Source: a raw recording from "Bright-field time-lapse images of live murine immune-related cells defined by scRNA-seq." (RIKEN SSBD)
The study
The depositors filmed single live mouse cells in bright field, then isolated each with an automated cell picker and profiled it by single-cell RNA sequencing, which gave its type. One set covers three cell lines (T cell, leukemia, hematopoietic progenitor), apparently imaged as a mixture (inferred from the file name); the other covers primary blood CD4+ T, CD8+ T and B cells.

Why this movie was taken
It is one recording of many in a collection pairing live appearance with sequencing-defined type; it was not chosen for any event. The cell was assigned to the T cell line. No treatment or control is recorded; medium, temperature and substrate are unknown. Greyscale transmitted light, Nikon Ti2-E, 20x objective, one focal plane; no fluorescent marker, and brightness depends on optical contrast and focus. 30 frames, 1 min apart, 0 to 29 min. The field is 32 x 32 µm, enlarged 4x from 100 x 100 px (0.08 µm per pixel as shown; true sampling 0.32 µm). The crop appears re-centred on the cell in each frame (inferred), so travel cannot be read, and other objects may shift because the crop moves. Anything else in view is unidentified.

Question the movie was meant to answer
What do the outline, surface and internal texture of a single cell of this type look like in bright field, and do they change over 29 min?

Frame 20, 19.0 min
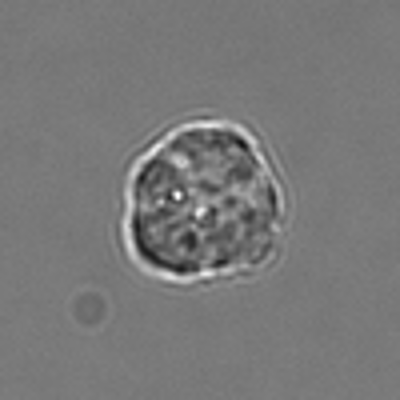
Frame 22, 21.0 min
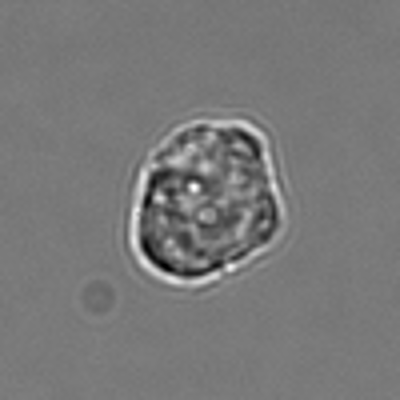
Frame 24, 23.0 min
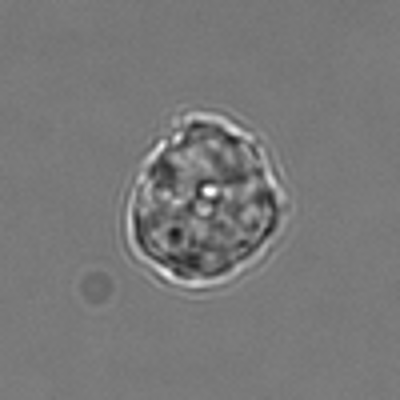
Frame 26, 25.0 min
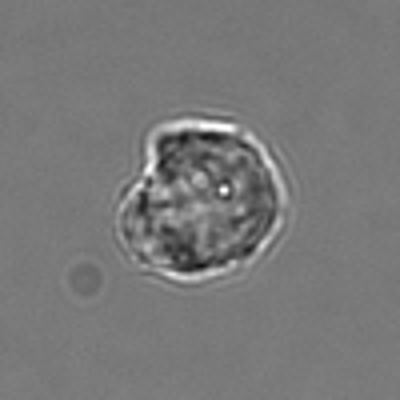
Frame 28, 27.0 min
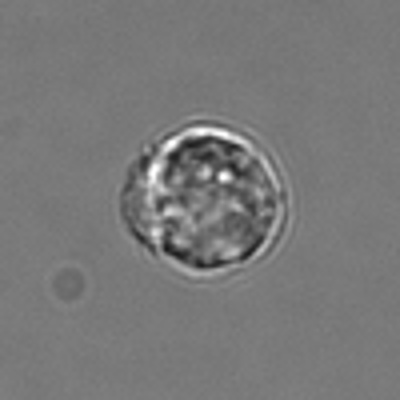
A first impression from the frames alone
Two internal bodies make about a half-turn around each other, then stop when the cell contracts. Seen: by eye, the line from pale disc to bright dot turns clockwise at every step from 19 to 25 min. It goes from pointing up-left, through straight up (about 22 min), to right and slightly down, roughly 170 degrees in 6 min. It then stays put or drifts back by some 30 degrees to 29 min. The fastest turn (23-25 min) comes just before the outline loses about a tenth of its area. Outline steps and notches do not travel clockwise with the bodies. The notes give about 100 degrees for 23-25 min and treat the earlier moves separately. Inference: the organelle-rich interior, perhaps with the nucleus, swirled inside a cortex that was reshaping on its own, and contraction or re-anchoring stopped it. Tilting or partial rolling could give part of the projected turn, and the disc's identity at 19-20 min is uncertain.

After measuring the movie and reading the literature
Two bodies in a T cell turn together
In one live mouse T-line cell, the line joining two small refractile bodies swings about 170 degrees in six minutes while the outline does not turn, but one focal plane a minute cannot tell a turning interior from two bodies moving separately.

What cannot be settled comes first. Whether the interior turned as a unit needs depth and faster frames; neither exists. Texture tracking failed, nuclear involvement was not tested, and the claim that contraction stopped the motion rests on one coincidence.

What is seen, in one pair in one cell, is clear. From 19 to 25 min the line from a pale disc to a bright dot swings clockwise by 172 degrees (154-188 with position error). The disc is insecure for the first two minutes; the better-seen part, from 21 min, turns 135 degrees. The angle then holds and drifts back by about 33 degrees. The outline shifts by only about 10 degrees over the same six minutes. Debris nearby keeps its profile, so a focus change is unlikely.

My first reading was two bodies crossing on separate paths. Part of the evidence supports it. The two fastest steps come mainly from the disc's own movement. Persistent independent tracks with the measured step lengths produce so regular a turn in 10% of simulations, although plain random walkers do so far less often. The pair was chosen after looking.

A fairer test went partly against that reading. A smooth rigid rotation about the cell centre fits both tracks to 1.3-1.4 px, as well as synthetic rotations do; 13% of independent tracks fit as well, and 16% of those that also show the turn (4 of 25). The fit has few spare data points, so it permits rotation without proving it. It needs about 156 degrees in plane, which the outline does not share. If the rotation is real, an interior turning beneath the cortex suits it better than the whole cell rolling, though a reshaping outline is an imperfect mark. Interior texture gave no support: neighbouring frames resemble each other no more than unrelated ones.

Projection could have produced or exaggerated the turn, since depth is lost. One-minute sampling could hide exchanges of identity. The crop moves both bodies alike and cannot alter the angle between them.

No two-body half-turn was seen in five other movies (0 of 5, by eye, every second frame in three). Mobile single bodies were seen in two, both T cell line. One travels about 165 degrees round its cell and mostly returns, but rolling or interior rotation could also do that.

The cell's area falls 13% from 25 min, as the turn stops. A similar fall at 12-14 min had no visible pair to compare.

The record has no paper. The nearest paper I opened, PMC2943471, shows separately mobile granules in NK cells. I put separate movement at 45%, interior rotation at 35% and whole-cell tilting at 15%. Nuclear and surface labels in z-stacks every few seconds would decide.

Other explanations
1. Interior turning as a unit under a cortex that does not: about 35%. For: the rigid fit above needs about 156 degrees in plane over 19-25 min, in smooth steps of 11-35 degrees (108 degrees over 21-25), while the outline shifts about 10. Against or limiting: 28 coordinates against 22 fitted values; 4 of 25 independent tracks with the same turn fit as well; the test was made after looking; disc steps about the centre are irregular. Masked interior texture does not show rotation: neighbouring frames match at 0.38-0.58, unrelated ones at 0.42-0.54, although synthetic 24-degree turns are recovered with 70% of another frame mixed in; texture decorrelation makes this a failed test, not a refutation. Nuclear involvement is untested. 2. Whole-cell tilting or rolling: about 15%. For: rigid fits allow out-of-plane parts of 4-26 degrees per step; the bodies change focal appearance. Against: most of the fitted turn is in plane and the outline does not follow, though a rapidly reshaping outline is an imperfect mark. 3. Disc misidentified at 19-20 min: about 30% for those frames; it shortens the turn to about 135 degrees. 4. Contraction or re-anchoring stopped the turn: untested; one coincidence in one cell. 5. Crop, focus or frame artefact: under 5%; a relative angle ignores crop shifts. Projection is a separate matter and is the main ambiguity.

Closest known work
Nearest opened: PMC2943471 (passages only), lytic granules tracked in 3D in unstimulated NK cells; about 70% mobile, with random, caged, directed and complex motion, and nocodazole raising the immobile cytosolic fraction from 31% to 71%. Same: separately mobile bodies in a lymphoid cell. Different: fluorescent granules, seconds not minutes, no pair or interior turning in the passages read. PMC5155589 (opened, passages): particles in Acanthamoeba move superdiffusively relative to the cell centroid, driven largely by myosin II; different organism, and no turning reported in the passages read. PMC2705188 (opened, passages): contractility of non-adhering cells; bears on shape change only. PMC13503823 (not opened, abstract): endo-lysosomes gather at the T cell uropod. Left as new: only a slow joint half-turn of two bodies in a T-line cell under a non-turning outline, if it is a real rotation. Nuclear rotation in other cells is established knowledge, but my searches for it returned no matching paper to open.

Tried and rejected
Automatic peak finding caught mainly the rim. The first rigid 3D fits were uninformative: unconstrained, the radius was impossible (387 px; 2 of 12 shuffles fitted better). Bounded, the real fit (1.17 px) was below all six shuffles (1.20-2.54), but the synthetic control with known 25-degree steps also returned jumps up to 158 degrees, so the jumps are no evidence against rolling. My earlier use of them, and of the changing projected separation, against coherent motion is withdrawn: tilt of a rigid pair also changes separation. A smooth fit limited to 60 degrees per step, with synthetic positive controls and independent-track nulls, replaced them and went partly against my first reading. Texture registration did not work on real neighbouring frames. Outline shifts after 26 min are unreliable (correlation about 0.5). Two last literature searches were refused.

